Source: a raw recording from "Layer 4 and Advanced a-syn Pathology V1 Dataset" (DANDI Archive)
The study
Alpha-synuclein preformed fibrils, which seed Lewy-like aggregates, were injected into mouse primary visual cortex (V1), and neuronal calcium was later imaged there in living mice. The collection follows layer 4 activity at 3-6 months and activity at an advanced stage, from 11 months, after injection.

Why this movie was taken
It is one of many runs, a spontaneous run (spont01) from Thy1-jRGECO1a mouse 1225, 11 months after injection. Whether this mouse received fibrils or was a control is not stated. Two-photon imaging of jRGECO1a, a red calcium indicator in excitatory neurons that brightens when they fire; it does not label aggregates. Left: fluorescence at fixed contrast. Right: same field, dF/F above each pixel's 30th percentile in this clip, black 0% to white +34%; fine speckle is noise, embossed edges are tissue motion. The 59.6 s excerpt has 150 frames, 0.4 s apart, each averaging 4 raw frames taken at 10 Hz (raw 1259-1858 of 3000), rigidly aligned and smoothed in space and time, so brief events are blurred. Bleaching is uncorrected. Depth and scale are not given; the picture may be rotated or mirrored. The excerpt was not chosen for its content and may be uneventful.

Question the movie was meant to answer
What spontaneous calcium activity, if any, do excitatory neurons in this V1 field show, where and when?

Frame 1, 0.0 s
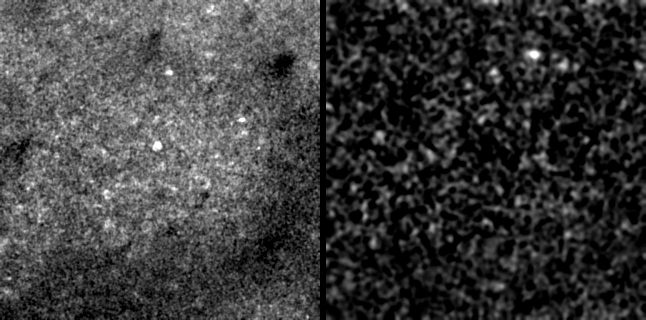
This field is a patch of living mouse V1 in which excitatory neurons carry jRGECO1a. When such a neuron fires, voltage-gated channels admit calcium, the indicator binds it and brightens, and the signal fades over roughly a second as pumps and buffers clear the calcium. With no stimulus presented, any firing reflects ongoing cortical input and recurrent excitation, which in awake mice also varies with arousal and movement. The run asks which cells fire this way 11 months after injection. In other work, alpha-synuclein aggregates disturb synapses and cortical activity, but this mouse's treatment is unstated and aggregates are unlabelled.

At the outset the network is mostly quiet. One compact structure stands well above its own baseline in dF/F, matching a small, modestly bright patch in the fluorescence; it is probably a small soma or a dendrite cut in cross-section, already in a calcium transient. A few fainter neighbours barely exceed noise. The brightest compact spots near the centre show no matching dF/F rise, so their brightness is not evidence of firing now; they may be indicator stored in lysosomes, as jRGECO1a is known to do, or age-related lipofuscin. Diffuse neuropil fills the rest, interrupted by dark patches that are probably blood vessels or their shadows.

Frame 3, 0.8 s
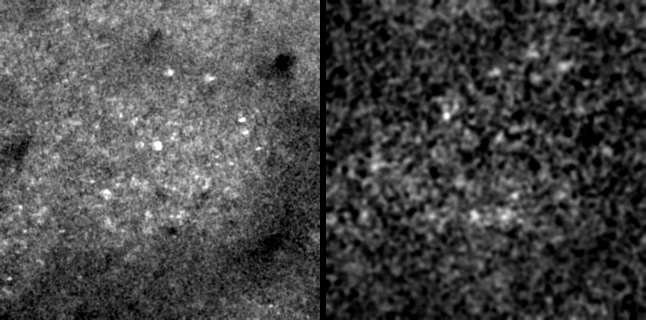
Excitatory neurons across the field probably receive a pulse of shared input: neuropil dF/F climbs from about 2% to 6% above baseline by 0.8 s, in every part of the field and most in the middle and lower tissue. Neuropil calcium pools many dendrites and axons, so a rise this broad and this small suggests weak synaptic drive or sparse firing spread over many cells, rather than strong firing of a few. Compact sites join it: one nearer the centre is up by 0.4 s and still up at 0.8 s, when several small spots in the lower central tissue have brightened together. The structure that was active at the start fades to about half its rise over the same 0.8 s. In other Thy1-jRGECO1a mice the half-decay is 0.1-0.2 s (PMC6181368), so if this is calcium, its firing tapers off rather than stopping at once.

A slight axial shift of the brain remains a real alternative for individual compact spots, since some fade while others sharpen. It explains the broad rise less well, because the persistent small puncta across the field keep nearly the same contrast.

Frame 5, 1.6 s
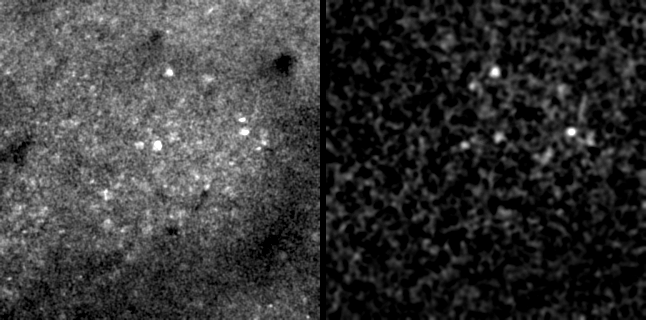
The shared pulse is ending: neuropil dF/F falls from about 6% to 1% between 0.8 and 1.6 s across most of the field, as pumps and buffers clear calcium from dendrites and axons. The cluster in the lower central tissue is still up at 1.2 s and almost gone by 1.6 s. A faint structure beside the central spot, on the side facing the right-hand spots, rose with the neuropil and is still up at 1.6 s, so it may be a neuron driven by the same input. A rise and fall this brief and this widespread is what weak synchronous input would produce.

Tissue movement is present as well. Two compact structures, one in the upper field and one toward the right, climb steadily from 0.8 to 1.6 s. Both were already bright and compact, another such spot in the upper field nearly vanishes, and a thin dark streak, probably a small vessel, sharpens in the lower central tissue. Calcium in neurons would not bring a vessel into view, so these two structures are insecure evidence of firing, whereas a small axial shift would not easily dim neuropil everywhere at once.

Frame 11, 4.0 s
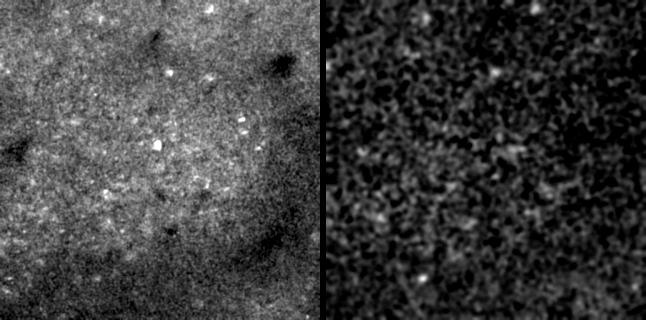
Excitatory neurons are quiet until about 3.2 s, and then a new shared rise begins. Neuropil dF/F sits near zero from 2.0 to 3.2 s and reaches about 3% by 4.0 s, mainly across the middle and lower field, probably as weak synaptic input recruits many dendrites and axons. A spot in the lower tissue starts earlier: it is weakly up at 2.8 s, about 55% above its own baseline by 3.6 s, and still up at 4.0 s. It has no bright counterpart at rest, so it is a fair candidate for a dim soma or dendrite that keeps firing.

Other small structures take turns in a way that fits tissue passing through the imaging plane. The upper compact structure stays high until 2.4-2.8 s and declines to a residue over the next second. The one toward the right drops by 2.0 s, while a close neighbour peaks at 2.4-2.8 s and then disappears; this exchange could be calcium or a small tilt. A broader patch left of centre at 2.8 s is nearly gone at 3.2 s, too brief and faint to separate from noise. Vessel shadows change outline and bright spots sharpen at the upper edge, so some movement accompanies the neuropil rise.

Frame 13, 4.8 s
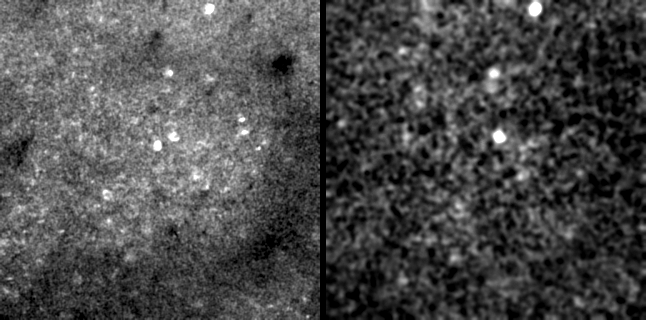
The shared rise peaks: neuropil dF/F reaches about 7% above baseline at 4.8 s and is up in every part of the field, probably because many dendrites and axons take in calcium together. A structure beside the persistently bright central spot, on the side facing the right-hand pair, climbs with it from about 20% at 4.0 s to 56% at 4.8 s and reaches the top of the dF/F scale, while its neighbour hardly changes. A local climb this large during a field-wide rise is what a small soma or dendrite firing within a network event would show. Two bright spots farther up, one at the upper edge, rise as well.

A change in excitation light would brighten the always-bright spots in proportion, and the brightest of them barely change. Some movement is still likely: one member of the pair toward the right brightens, the small dark profile below centre, probably a vessel, loses contrast, and the lower-tissue spot falls to about a third of its peak. These local exchanges could explain the upper spots, but not easily a rise that is shared by the whole field while its small puncta stay in focus.

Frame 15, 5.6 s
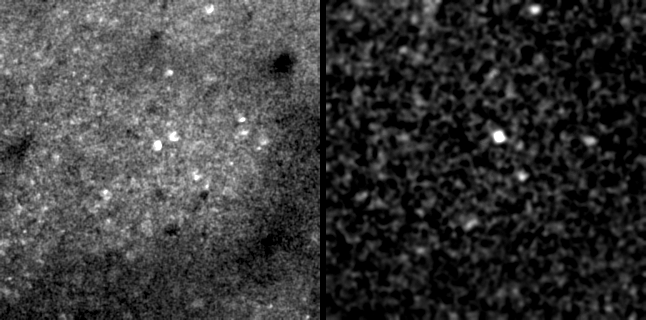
The network event subsides while one structure keeps its calcium high. Neuropil dF/F falls from about 7% to 2% between 4.8 and 5.6 s, a pace that fits calcium clearance from dendrites and axons once shared input stops. The structure beside the central spot, on the side facing the right-hand pair, stays 55-59% above its baseline throughout. jRGECO1a itself decays within a fraction of a second in other Thy1 mice (PMC6181368), so if this is a neuron, it keeps firing after the network has quietened. A smaller spot below it rises during the event, peaks at 5.2 s and eases by 5.6 s, as a more briefly active cell or dendrite could.

The upper structure fades to a trace and the upper-edge one dims. Two small dark profiles below centre, probably vessels, darken and sharpen in the same interval, so a small axial shift accompanies the fall and may explain those losses. A bright static structure held in focus is the remaining alternative for the persistent one beside the central spot.

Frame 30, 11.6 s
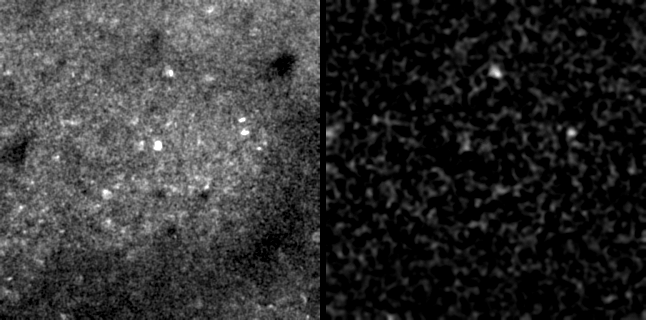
The structure beside the central spot, on the side facing the right-hand pair, loses its calcium gradually: from about 51% at 6.0 s to 33% at 6.8 s, 21% at 7.6 s and baseline by about 8.6 s. Over this time the central spot and the surrounding puncta stay in ordinary focus. Firing that tapers off over two to three seconds after a shared pulse would look like this, and the smooth decline makes it a good candidate for a neuron. Neuropil stays within about 2% of baseline, so no further broad drive is seen.

Other structures still come and go as if the tissue moved. A second neighbour, on the opposite side of the central spot, flickers on at 6.8-7.2 s and again at 9.2 s, each time with the lower member of the right-hand pair, which suggests shared focus more than shared firing. The upper compact structure stands out at 7.6 s, is absent at 8.8 s and returns by 11.6 s. Both times it is up, a small dark profile below centre, probably a vessel, is faint. The upper-edge spot is bright at 10.0-10.4 s, when that profile is sharp, and is lost by 11.6 s. Firing would not be tied to vessel focus, so these look more like structures moving in and out of plane.

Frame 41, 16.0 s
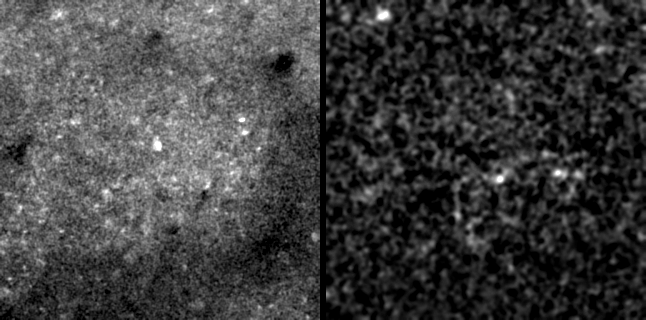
Excitatory neurons stay near baseline until 15.2 s and then join a new shared rise. Neuropil dF/F climbs from zero to about 3.5% by 16.0 s across much of the field, and several separate compact sites rise with it: one near the upper-left edge from nothing to about 40%, and two in the lower central tissue to about 45-50%, the left of which had begun to rise by 14.4 s. Faint thin streaks may be dendrites carrying calcium. Onset within 0.8 s at sites that were previously flat, together with the neuropil, is what a few neurons firing within weak shared input would produce.

Movement is not absent: the upper compact structure disappears from the fluorescence and the small vessel below centre blurs in the same step. However, the small puncta across the field keep their contrast, so a focus change is less likely to explain the distant sites that rise together.

Earlier, at 13.2-13.6 s, the neighbour on the side of the central spot away from the right-hand pair returns together with the central spot and the lower member of that pair, and all fall by 14.4 s. Such shared timing among always-bright structures suits focus change.

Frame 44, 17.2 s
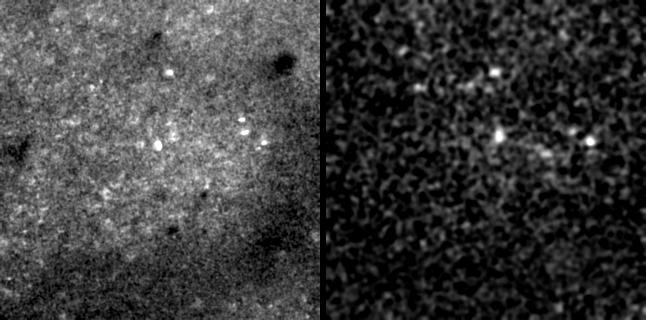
The shared event peaks and its cells shut off at different times. Neuropil dF/F reaches about 4% at 16.4 s and eases to under 3% by 17.2 s. The upper-left-edge site and the right lower central site peak at 16.4 s, at 45-50%, and lose most of that by 17.2 s; the left lower central site peaks at 16.0 s and is low by 16.8 s. Decay within about a second is what calcium clearance in jRGECO1a neurons would give. A further site above centre jumps to about 53% at 16.4 s, is still up at 16.8 s and is gone by 17.2 s, a compact transient of the same kind. The neighbour of the central spot on the side facing the right-hand pair comes in later, climbing from about 17% to 40% between 16.4 and 17.2 s, as it would if the neuron kept firing after the neuropil peak.

Over the same time the upper compact structure returns, and from 16.4-16.8 s the opposite neighbour of the central spot and the lower pair member brighten together, with a spot beside the pair. The small vessel below centre sharpens, so tissue movement probably accounts for much of this second group.

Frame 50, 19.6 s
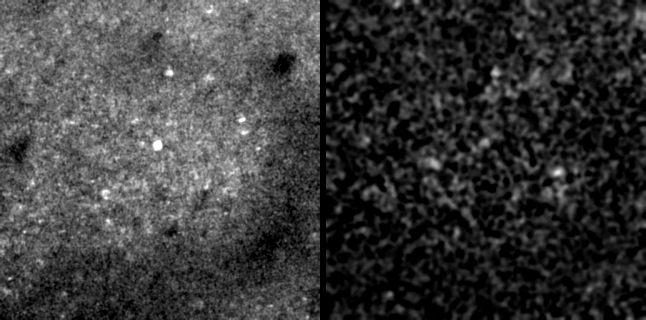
The network event fades slowly, with a few cells outlasting it. The pair-side neighbour of the central spot declines smoothly from about 40% at 17.2 s to 22% at 18.0 s and 15% at 19.2 s, as calcium would after firing tapers off. Neuropil dF/F makes a second small rise to about 3% at 18.0-18.4 s and is still about 2% up at 19.6 s, so weak shared drive seems to linger. The right lower central site, already active at 16.0-16.4 s, returns: barely up at 18.8 s, it reaches about 38% by 19.6 s, with no bright compact counterpart in the fluorescence. A dim soma or dendrite that fires twice within four seconds would look like this. A patch left of centre strengthens more gradually and remains ambiguous.

Movement still contributes. The upper structure and the spot beside the right-hand pair weaken by 18.4 s, the upper-edge spot rises only transiently at 17.6-18.0 s, the small vessel below centre blurs by 18.0 s, and the always-bright central spot dips at 18.0-18.4 s before recovering.

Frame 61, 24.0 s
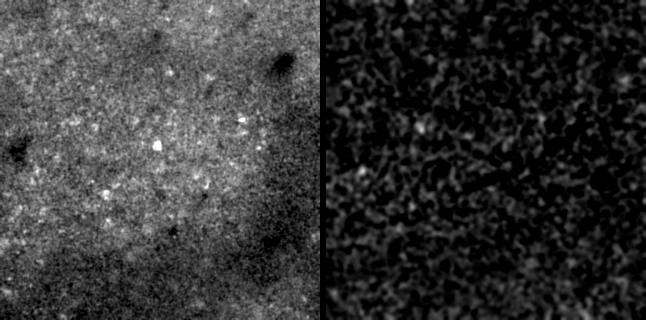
One neuron-sized structure toward the left gives a convincing calcium transient. It rises from nothing at 22.0 s to about 69% at 23.2 s, falls to 55% at 23.6 s and is still about 31% up at 24.0 s, so it decays instead of vanishing. Calcium would enter fast during a burst and clear more slowly as firing tapers off. The dark profile beside it, probably a vessel, narrows near its peak, but other small puncta around it keep ordinary focus and the spot fades while that profile stays narrow, so movement is a weaker explanation. At the same time neuropil dF/F rises to about 3% at 22.8 s and is below 1% by 24.0 s, and the upper-left-edge site that fired at 16 s rises again to about 22%. Together these look like a smaller repeat of the earlier shared events.

Before it, the right lower central site is gone by about 20.4 s, as clearance would predict. A site near the upper-right edge stays about 40% up from 20.4 to 21.6 s. The opposite neighbour of the central spot and the lower member of the right-hand pair rise together at 21.2 s, and the upper and upper-edge structures follow by 22.4 s; that exchange still fits tissue moving through focus.

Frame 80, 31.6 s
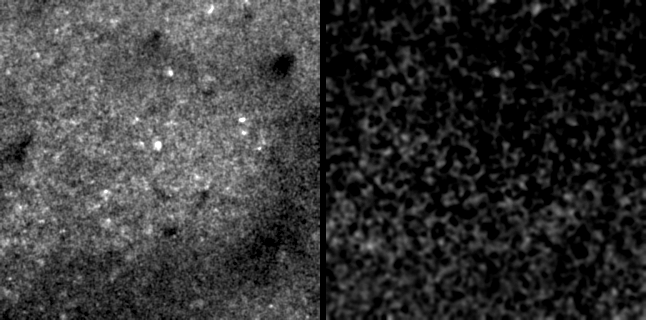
The left-hand neuron candidate completes its decay, from about 31% at 24.0 s through 22% at 24.8 s to baseline by about 27 s, a smooth tail that fits firing tapering off while calcium is cleared. A second local episode follows at 26.8-27.6 s. The spot beside the right-hand pair, up since 26.0 s, strengthens to about 47% and gains a second lobe, as an adjoining dendrite or second cell could give, and a site beside the upper structure reaches about 47% at 27.2 s; both fall by 28.4 s. Neuropil dF/F stays below 1%, so if these are neurons, they fire without broad drive. They rise while the small puncta are well in focus, though the spot beside the pair shares some of its timing with focus-linked structures.

The opposite neighbour of the central spot is up at 25.2, 26.0, 27.6 and 30.4 s, mostly with the lower member of the pair, and at its main peaks the small vessel below centre is blurred. Calcium has no reason to follow vessel focus, so this recurring pair probably reports movement.

By 31.6 s neuropil dF/F rises weakly across the lower field, about 3-4%, with a sharp vessel. Weak local synaptic drive is possible, though tilt remains an alternative.

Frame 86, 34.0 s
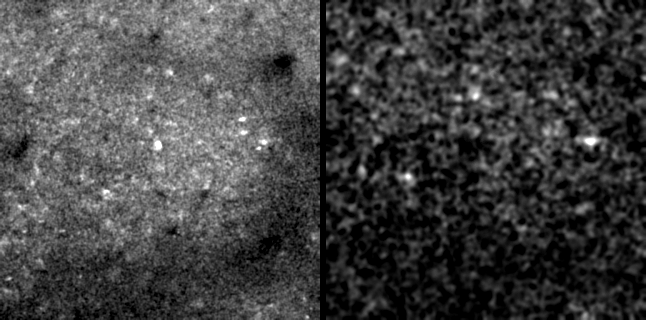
Excitatory neurons show one sustained local rise and then the abrupt start of a broad event. Between 33.6 and 34.0 s neuropil dF/F jumps from under 1% to about 4%, strongest across the upper and middle field, and compact sites brighten above centre and toward the left, one of them to about 44%. Shared input can recruit dendrites and axons this fast. The left-hand neuron that fired at 23 s is already rising again, to about 28%, so a cell with a convincing earlier transient takes part. The upper and upper-edge structures dim and two small dark profiles, probably vessels, shrink in the same step, so movement accompanies the rise, but the small puncta across the field stay in focus and movement is a poor explanation for a brightening this wide.

Before it, the spot beside the right-hand pair emerges by 32.0 s and climbs to the top of the dF/F scale by 34.0 s. jRGECO1a responds to a brief burst within a fraction of a second, so a two-second climb would need continued firing; slow drift into focus explains it as well. The lower member of the pair peaks at 32.8 s and is gone by 33.6 s, so the two do not share one drive. The weak lower-field neuropil rise at 31.6 s fades without developing.

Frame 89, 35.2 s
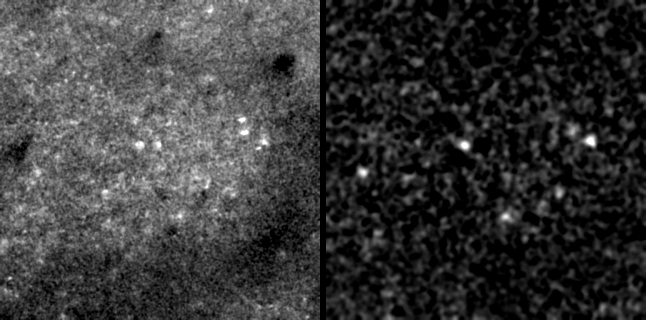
A network event rises and falls across the field in about two seconds. Neuropil dF/F peaks at about 6.5% at 34.4 s, with every part of the field raised, then falls to 4.6% at 34.8 s and 1.5% at 35.2 s. Brevity does not argue against calcium here: jRGECO1a loses half its signal within 0.1-0.2 s in other Thy1 mice (PMC6181368), so a synchronous volley should end this quickly. The left-hand neuron peaks with it at about 61% and decays to 30% by 35.2 s, repeating the transient it gave at 23 s. Two lower central spots rise at 34.4 s, peak at 34.8 s and then weaken, the right one more. Several cells therefore seem to fire within one pulse of shared input.

Movement is present too, perhaps because the animal moves when the network is activated. The always-bright central spot shrinks by 34.8 s, and its opposite neighbour, away from the right-hand pair, appears abruptly at 35.2 s as the vessel below centre fades. The spot beside the right-hand pair stays high throughout; sustained firing could do this, but so could a static structure remaining near focus.

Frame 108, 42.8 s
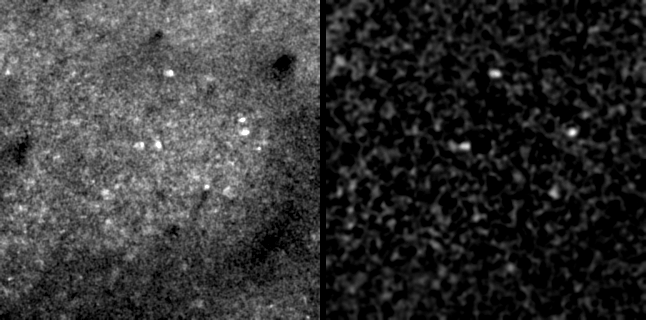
Excitatory neurons show two smaller possible events, mixed with clear movement. The spots bright at 35.2 s are mostly down by 36.4 s. At 40.0-40.4 s neuropil dF/F rises by about 2.5%, and two sites that took part in the 34.4 s event return with it: the left lower central spot, at about 38%, and one toward the left, at about 26%. A partial repeat by the same cells would look like this. The spot beside the right-hand pair is also up, at about 55%, but so are the opposite neighbour of the central spot and the lower pair member, the small vessel below centre is blurred and the puncta are slightly less sharp, so this episode is less secure than the earlier ones.

A site below the right-hand pair then gives a better local candidate: it rises from 41.2 s, peaks at about 34% at 42.0 s and decays to about 19% by 42.8 s, with a 2% neuropil rise at 42.0-42.4 s and steady focus around it. It had also risen weakly at 34.4-34.8 s. A nearby dark streak, probably a vessel, lengthens as it dims, so movement is not fully excluded.

The opposite neighbour is up at 37.6 and 42.8 s while the vessel below centre is visible, so its focus is not tied to that vessel alone.

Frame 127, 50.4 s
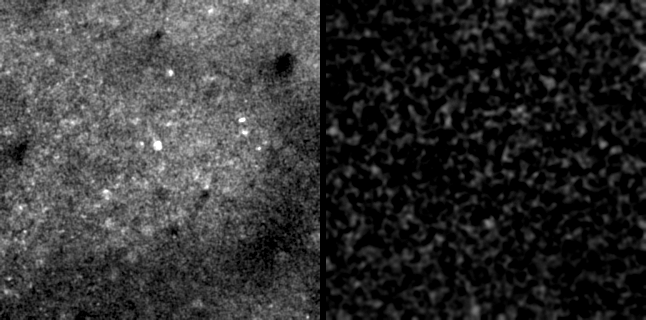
Excitatory neurons again produce scattered local rises without a strong network event, and by 50.4 s almost nothing stands above baseline. At 44.0 s the spot beside the right-hand pair peaks, with weaker rises at the right lower central site and at a site beside the upper structure, both of which were active before; the spot beside the pair is gone by 45.2 s, and the lower pair member then reappears alone at 46.4 s, so those two still share no consistent drive.

At 45.2 s a broader patch near the upper-right edge reaches about 38%, having risen since 44.4 s, with a diffuse neuropil rise around it, and both are gone by 46.4 s. A soma firing amid local synaptic input could look like this, making it a fair candidate. However, other compact structures drop out at the same moment, so tilt is equally plausible. At 48.0-48.4 s the right lower central site rises once more, to about 23%, with a 2% neuropil rise mostly in the lower field, which would fit weak local drive.

The upper structure is up at 48.0 s, and the opposite neighbour of the central spot joins it at 49.2 s while the small vessel below centre is distinctly dark. Both fall by 50.4 s as fast as calcium clearance could explain, but a nearby vessel streak shortens to a compact profile, favouring movement.

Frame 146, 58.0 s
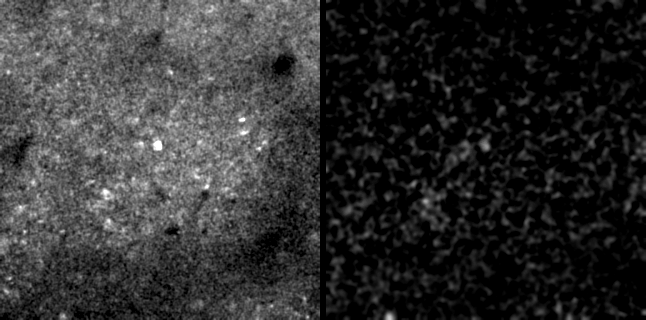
Excitatory neurons are at their quietest here, with neuropil dF/F at its lowest of the clip so far between 53 and 58 s, so there is no sign of widespread synaptic drive. The left-hand neuron gives only a small rise, to about 19% at 52.8-53.2 s, and the opposite neighbour of the central spot flickers on at 53.2-53.6 s with the lower member of the right-hand pair. At 55.6-56.0 s four structures stand out together: that neighbour, the lower pair member, the spot beside the pair, at about 55%, and a site near the upper-right edge, at about 59%. Most fall within a second, slowly enough for calcium clearance, and shared input could recruit several somata or dendrites briefly.

Movement still seems likelier for much of it. The neighbour and the lower pair member have repeatedly flickered together as focus changed, the upper structure and upper-edge spot have left the fluorescence by 54.4 s, and the upper structure returns at 56.8 s as the others fade. The neighbour brightens again at 57.2-57.6 s and is only a weak residue at 58.0 s. The upper-right site and the spot beside the pair remain possible firing cells, because they rise much further. A bottom-edge spot stays bright from 56.0 to 58.0 s, but tissue entering the field could do that.

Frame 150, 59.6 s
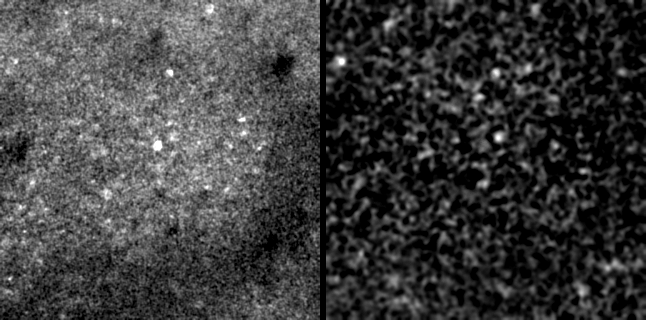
Excitatory neurons end the clip as another broad rise may be starting. Neuropil dF/F climbs steadily from 58.0 s and is about 3% higher by 59.2 s, across much of the field, with a further increase at 59.6 s. The last frame is grainier, probably from weaker smoothing at the clip's end, but the climb begins before it. A spot near the upper-left edge rises from about 7% at 58.0 s to 40% at 59.2 s, and the pair-side neighbour of the central spot, which rose with the pulses at 4.8 and 17 s, goes from nothing at 58.8 s to about 32% at 59.6 s. Weak shared input recruiting these cells would look like this; the clip ends before any decay can be seen.

Tissue movement is again mixed in. The central spot rises modestly to 58.4 s, eases through 59.2 s and is lost from dF/F by 59.6 s as it changes outline, the bottom-edge spot is fading by 58.8 s, and a patch left of centre appears at 58.8 s and then weakens. By 59.6 s the upper structure stands out as the lower member of the right-hand pair dims and the small vessel below centre nearly vanishes, which firing would not cause.

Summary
When excitatory neurons fire, calcium enters, jRGECO1a brightens, and the signal fades within about a second as pumps and buffers clear the calcium. Neuropil dF/F pools this signal from many dendrites and axons. Over 59.6 s the field showed repeated weak, brief, field-wide neuropil rises: about 6% at 0.8 s, 7% at 4.8 s, 4% at 16.4 s, 3% at 22.8 s and 6.5% at 34.4 s, with perhaps another starting at 59 s. Each completed rise had fallen substantially within one to two seconds, the one at 16.4 s more slowly. Compact sites that are flat at other times tended to rise with them, which points to shared input recruiting a few cells rather than to tissue movement alone. The small puncta kept their contrast at these peaks and the brightest spots did not brighten in proportion, so neither focus nor excitation light explains them well. Movement is nevertheless real: several always-bright structures exchange repeatedly as the tissue shifts through the imaging plane.

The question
The movie answers this in part. Spontaneous activity is present but sparse and weak: small shared pulses, with a handful of compact sites active in or near them. The most convincing cell lies toward the left. It reached about 69% at 23.2 s with a smooth decay over about three seconds, and about 61% at 34.4 s, during two of the shared pulses. The neighbour of the central spot on the side facing the right-hand pair reached 59% at 5.2 s and 40% at 17.2 s, just after two pulses, and decayed smoothly each time. Sites near the upper-left edge, in the lower central tissue and above centre fired briefly at 16.0-16.4 s. The opposite neighbour of the central spot, the lower pair member, and the upper and upper-edge structures change with focus and are poor evidence of firing; the spot beside the right-hand pair is undecided. Axial movement was not measured directly, so none of these cells is beyond doubt. Treatment is unstated, so nothing here can be attributed to alpha-synuclein.

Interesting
1. Several compact spots stay bright without matching dF/F; the central one is the clearest. They may be indicator in lysosomes, which jRGECO1a forms in V1 neurons (PMC4846379) and in Thy1 lines (PMC6181368), or lipofuscin. I am fairly confident that their brightness alone is not firing, but unsure of their identity. Spectral imaging, unlabelled littermates and LAMP1 staining would help separate these.

2. Few structures here look like whole somata with darker nuclei. Another run from this mouse does show ring-shaped somata in a different field, so a plane rich in dendrites and axons is likelier than loss of labelled cells throughout, though local loss is possible. Confidence is moderate to low, because depth and scale are unknown. A z-stack, followed by NeuN and jRGECO1a histology of the same site, would test this.

3. The neuropil pulses are broad and brief, and partly recruit the same sites. In other V1 work neuropil fluctuations are coherent over at least 200 micrometres and depend on brain state (PMC5519560). In somatosensory cortex nine months after fibrils, synchrony rose during whisking (PMC8643497). Whether arousal or movement drives the pulses here is a guess. Running and pupil recordings would test it, and fast volumetric imaging with a calcium-insensitive marker would separate calcium from movement.

